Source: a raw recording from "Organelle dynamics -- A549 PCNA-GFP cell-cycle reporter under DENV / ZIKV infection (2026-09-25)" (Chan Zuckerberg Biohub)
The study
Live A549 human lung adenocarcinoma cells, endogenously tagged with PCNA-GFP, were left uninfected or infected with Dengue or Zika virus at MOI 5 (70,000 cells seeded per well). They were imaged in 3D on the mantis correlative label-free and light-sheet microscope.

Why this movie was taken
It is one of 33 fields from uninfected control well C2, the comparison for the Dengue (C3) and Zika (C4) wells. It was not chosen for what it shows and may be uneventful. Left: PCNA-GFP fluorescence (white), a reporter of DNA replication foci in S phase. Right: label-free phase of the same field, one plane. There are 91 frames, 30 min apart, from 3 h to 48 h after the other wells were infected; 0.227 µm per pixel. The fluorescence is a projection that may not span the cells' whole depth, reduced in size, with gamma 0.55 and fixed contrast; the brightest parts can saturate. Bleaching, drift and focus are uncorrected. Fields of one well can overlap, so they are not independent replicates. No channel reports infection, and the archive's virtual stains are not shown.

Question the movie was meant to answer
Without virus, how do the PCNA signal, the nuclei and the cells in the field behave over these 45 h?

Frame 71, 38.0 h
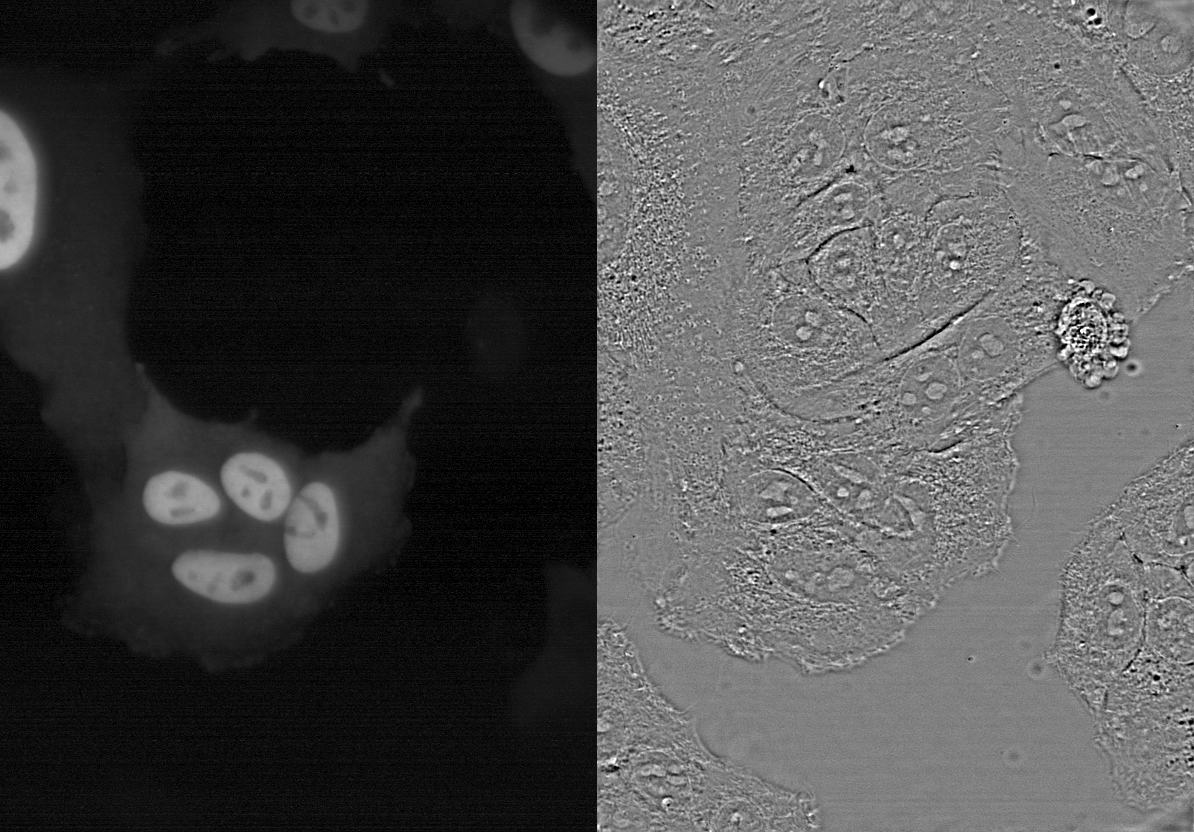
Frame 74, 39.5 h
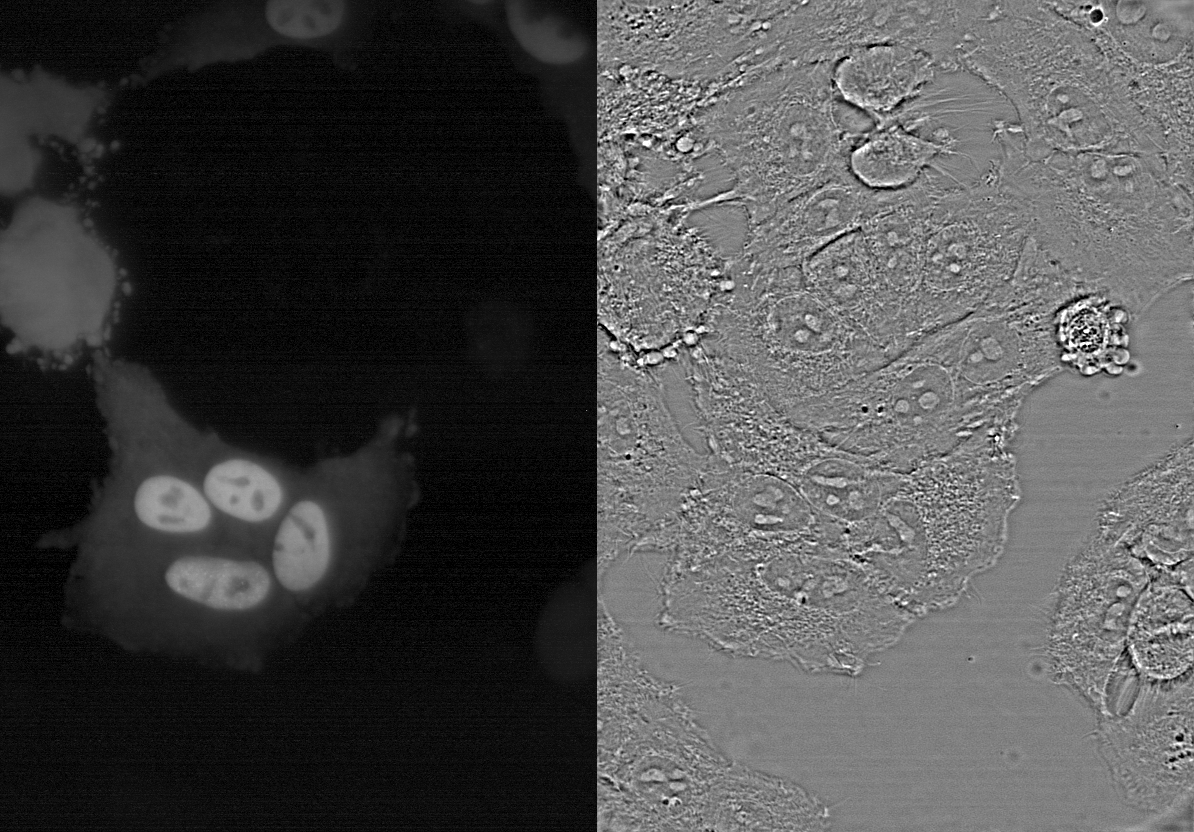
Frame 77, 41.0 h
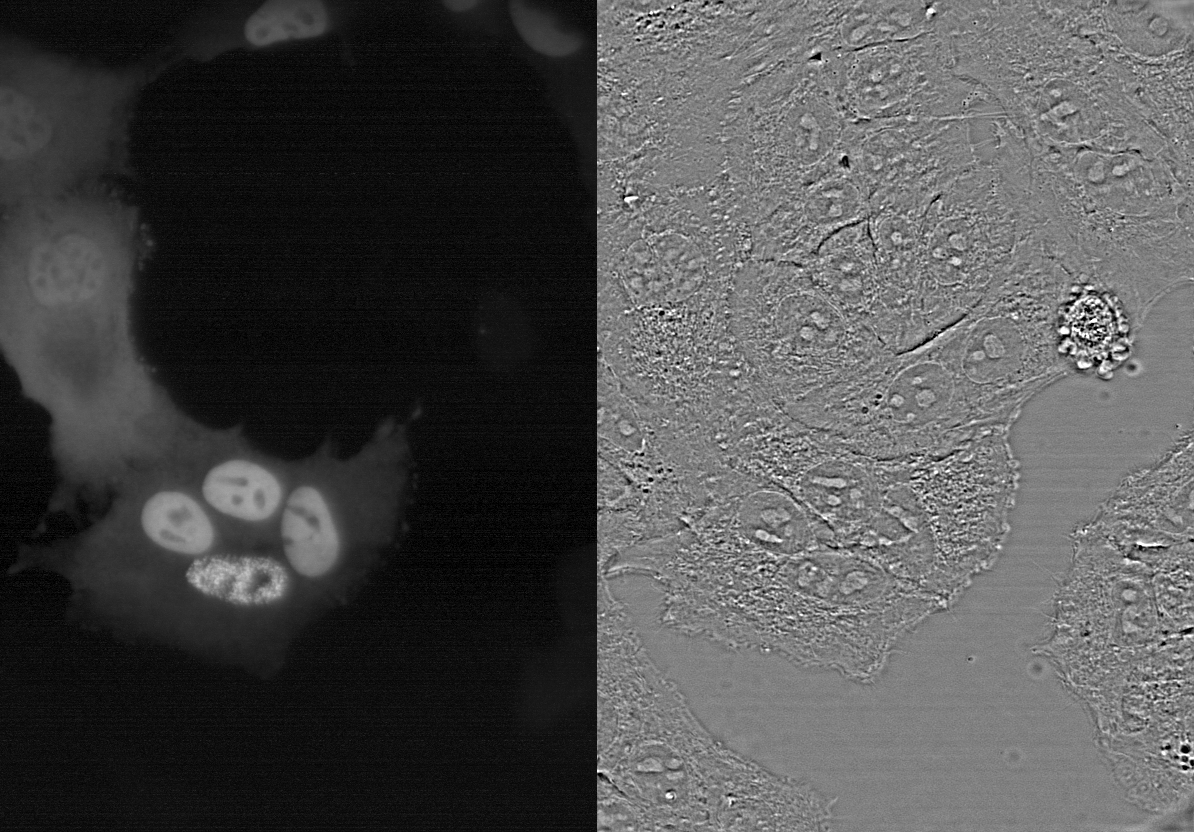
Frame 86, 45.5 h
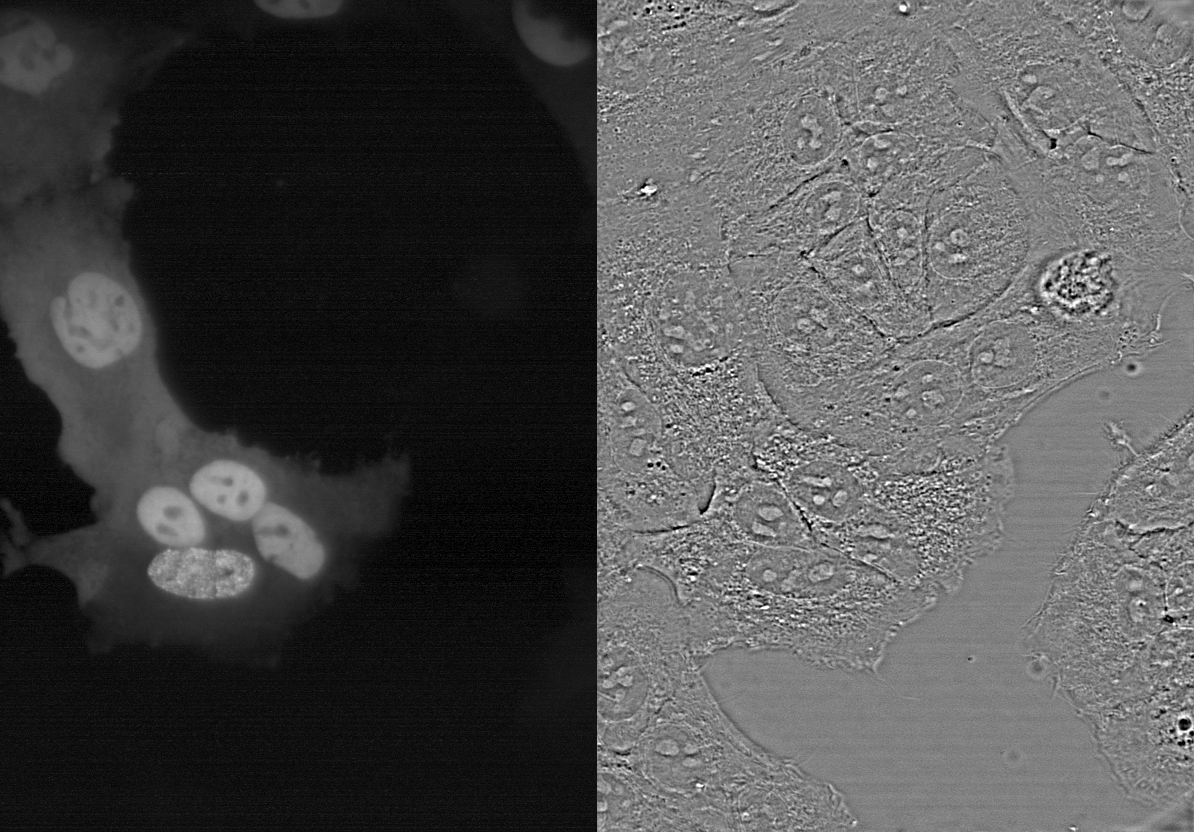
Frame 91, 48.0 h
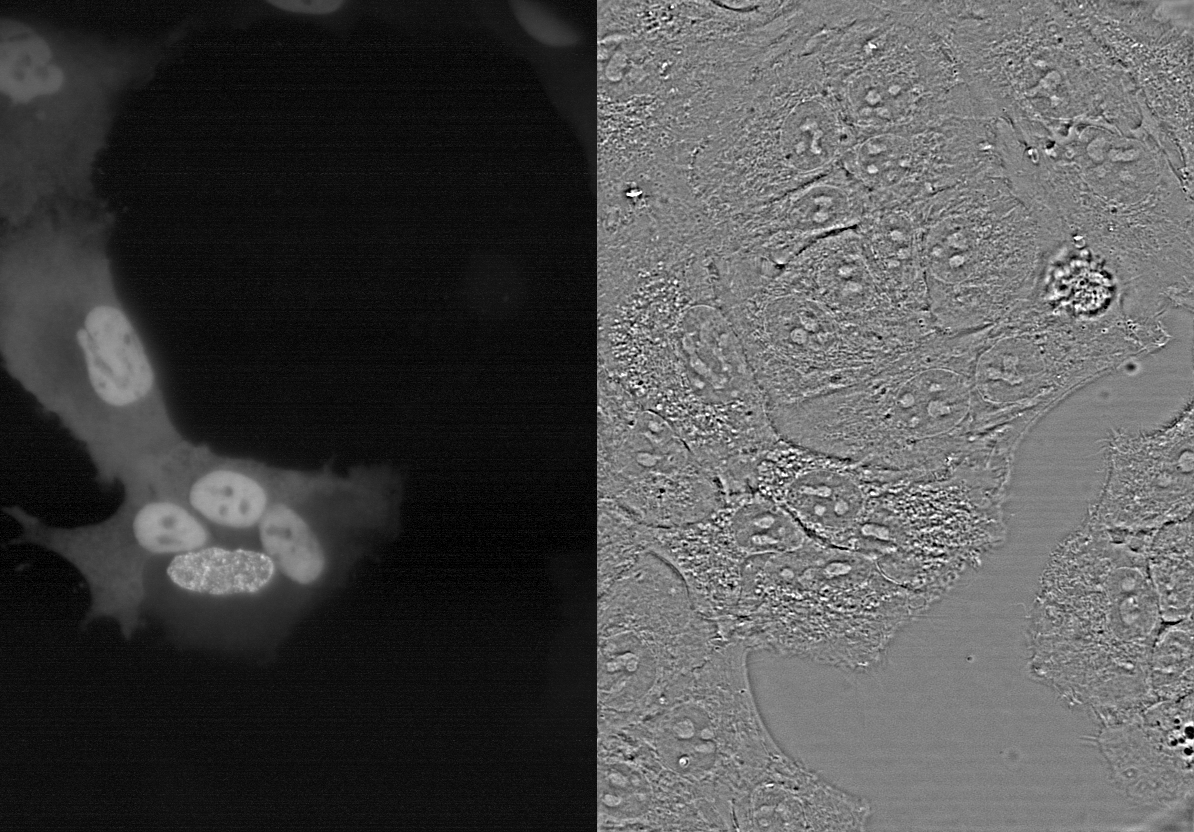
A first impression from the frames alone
Some daughter nuclei recover PCNA over hours and stay grooved, while others refill within half an hour. Seen: the daughters of the bright cell and all four granddaughters had PCNA-enriched nuclei by the first half-hour frame or so after cleavage. The edge neighbour's lower daughter cleaved by 39.5 h, had a barely visible nucleus at 40.0 h and only slight enrichment at 41.0 h. At 48 h it still kept much cytoplasmic PCNA and a nucleus crossed by a cleft and grooves. Its probable sister is also weakly enriched. Their mother had a large nucleus and the longest timed G2, about 6 h, and still looked angular rather than spherical at 39.0 h, when a PCNA-free bar crossed it. Inference: a large or polyploid cell, an irregularly rebuilt envelope, or segregation errors after incomplete rounding could limit import or retention. A thicker cytoplasm would also lower the apparent nuclear enrichment.

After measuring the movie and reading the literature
One daughter nucleus regains PCNA hours late
After one large uninfected lung-cancer cell divided, the daughter that could be measured took three to four hours to concentrate the replication protein PCNA in its nucleus as strongly as four neighbouring daughters had within about half an hour, but the difference is graded across cells and flattened images of a thick cell could explain part of it.

The deciding test, true concentrations in the raw 3D stacks, could not be run; nor could envelope, DNA or import markers be examined. What follows describes projected light, and projection could have produced part or all of the difference.

In mitosis the nuclear envelope opens and PCNA floods the cell; each daughter must then pull it back. Here a large cell at the left edge divides between 39.0 and 39.5 h, and its lower daughter recovers late. Its nuclear-to-cytoplasmic ratio is 1.1 at 40.0 h, 1.4 at 41.0 h and 2.0 around 43 to 43.5 h. Four of six comparison daughters give a usable half-hour reading, and all are already near 2 (1.7 to 2.7, depending on method). So one measured daughter of one division lags by about three hours, give or take half an hour. Its edge sister, at 1.9 two hours after cleavage, is low but not extreme.

The first reader's contrast is too sharp. Fast nuclei also keep filling for three to four hours, and 45 readings from 24 divisions in five fields of one well run continuously from about 1 to over 4; 7 of 45 are 1.5 or less, three of those with unreliable discs. The slow nucleus is not stuck: it reaches 3.1 to 4.2 by 48 h.

Weak daughters appear by eye in three of four other control fields, with sound numbers in two. In 0347 a round mother gives two smooth oval nuclei that are nearly invisible two hours later and enriched by the end. In 0092 an angular mother gives lobed nuclei that fill quickly, and her daughters later give weak nuclei. Neither grooves nor poor rounding predicts slowness in these examples, but they are few.

Size is the leading guess, at 40%. The mother's nucleus and mitotic body were the larger, even cut by the field edge, and once visible the nucleus brightens at 0.023 units per hour against 0.021 in two fast daughters. Against it, the first half-hour, where most of the difference arises, is not covered by that rate, so an early import delay remains possible.

Thickness alone stays at 30%. At 41.0-41.5 h nucleoli are as bright as cytoplasm. Contrast between nucleoplasm and nucleolus is 1.5 to 2.7-fold lower than in fast daughters at the same age, which suggests more than optics but does not prove it. Later divisions tend to be slower, yet one late daughter in this field is fast.

No source paper exists. The nearest opened paper, PMC11160728, already shows that full post-mitotic import can take two hours. What remains new is a small, unexplained spread between daughters.

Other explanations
1. Wholly projection thickness, about 30%. For: just-divided cells are domed; nucleoli are as bright as cytoplasm at 41.0-41.5 h; contrast grows as the cell spreads. Against: nucleolar contrast is still 1.5-2.7-fold lower unnormalised, though this is not decisive.
2. Irregular envelope rebuilding or missegregation delaying import, about 10%. For: cleft and grooves; missing early rise. Against: shape does not track speed in the examples seen: lobed X1/X2 in 0092 (N/C 4.3, 3.0) and grooved G3 (3.4) are fast, while two smooth oval nuclei in 0347 are slow (1.27, 0.96). Lobed Y in 0092 is slow by eye but reads 2.3, so exceptions cut both ways.
3. Incomplete rounding, under 5%. Against: one round mother with a plate in 0347 gives slow daughters, one angular mother in 0092 gives fast ones.
4. Cumulative light or time in culture, about 10%. For: N/C at +2 h falls with cleavage time (Spearman -0.40, p 0.007, but daughters are not independent and bad discs are included); the fast pair X in 0092 later gives weak daughters (by eye). Against: a daughter at the top of this field, cleaved at about 36 h, reads 5.3 at +2 h (dim, at the field edge).
5. Saturation: excluded in the mother nuclei sampled (no pixels at or above 254). Bleaching and focus were not measured separately. The remaining 5-10% is unassigned.

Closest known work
Nearest opened: PMC11160728 (passages). Knock-in GFP proteins in HeLa: STAG1 and CTCF enter daughter nuclei quickly, STAG2 takes about 2 h to full enrichment, and import needs pores. Same: hours-long post-mitotic nuclear import. Differs: compares proteins, not daughters; not PCNA.
PMC5464964 (passages opened): endogenous mRuby-PCNA disperses at envelope breakdown; nuclear level stays low 8-10 h after mitosis, then rises. Same kind of reporter; the passages read give no spread between daughters in early recovery.
Left as new: only the described spread between daughters in projected PCNA contrast, with a small sample and no cause.
Not opened, abstracts only: PMC11429855 (transport blocked at mitotic exit), PMC11123513 (envelope reassembly review), PMC10620154 (light-induced mitotic defects).

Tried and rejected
Two discrete classes: not supported, readings form a continuum. Grooves or angular mother as a predictor: contradicted by examples in both directions, too few for a statistic. Permanent retention failure: not supported, N/C 3.1-4.2 by 48 h and 0347's slow pair is enriched by frame 91. Ordinary import rate as a proven cause: withdrawn, because the early half-hour differs. The correlation with cytoplasmic signal: set aside as built in. Automatic segmentation failed on low-contrast and touching nuclei; discs were used as well and some were misplaced. Literature searches found no report of this daughter-to-daughter variation.

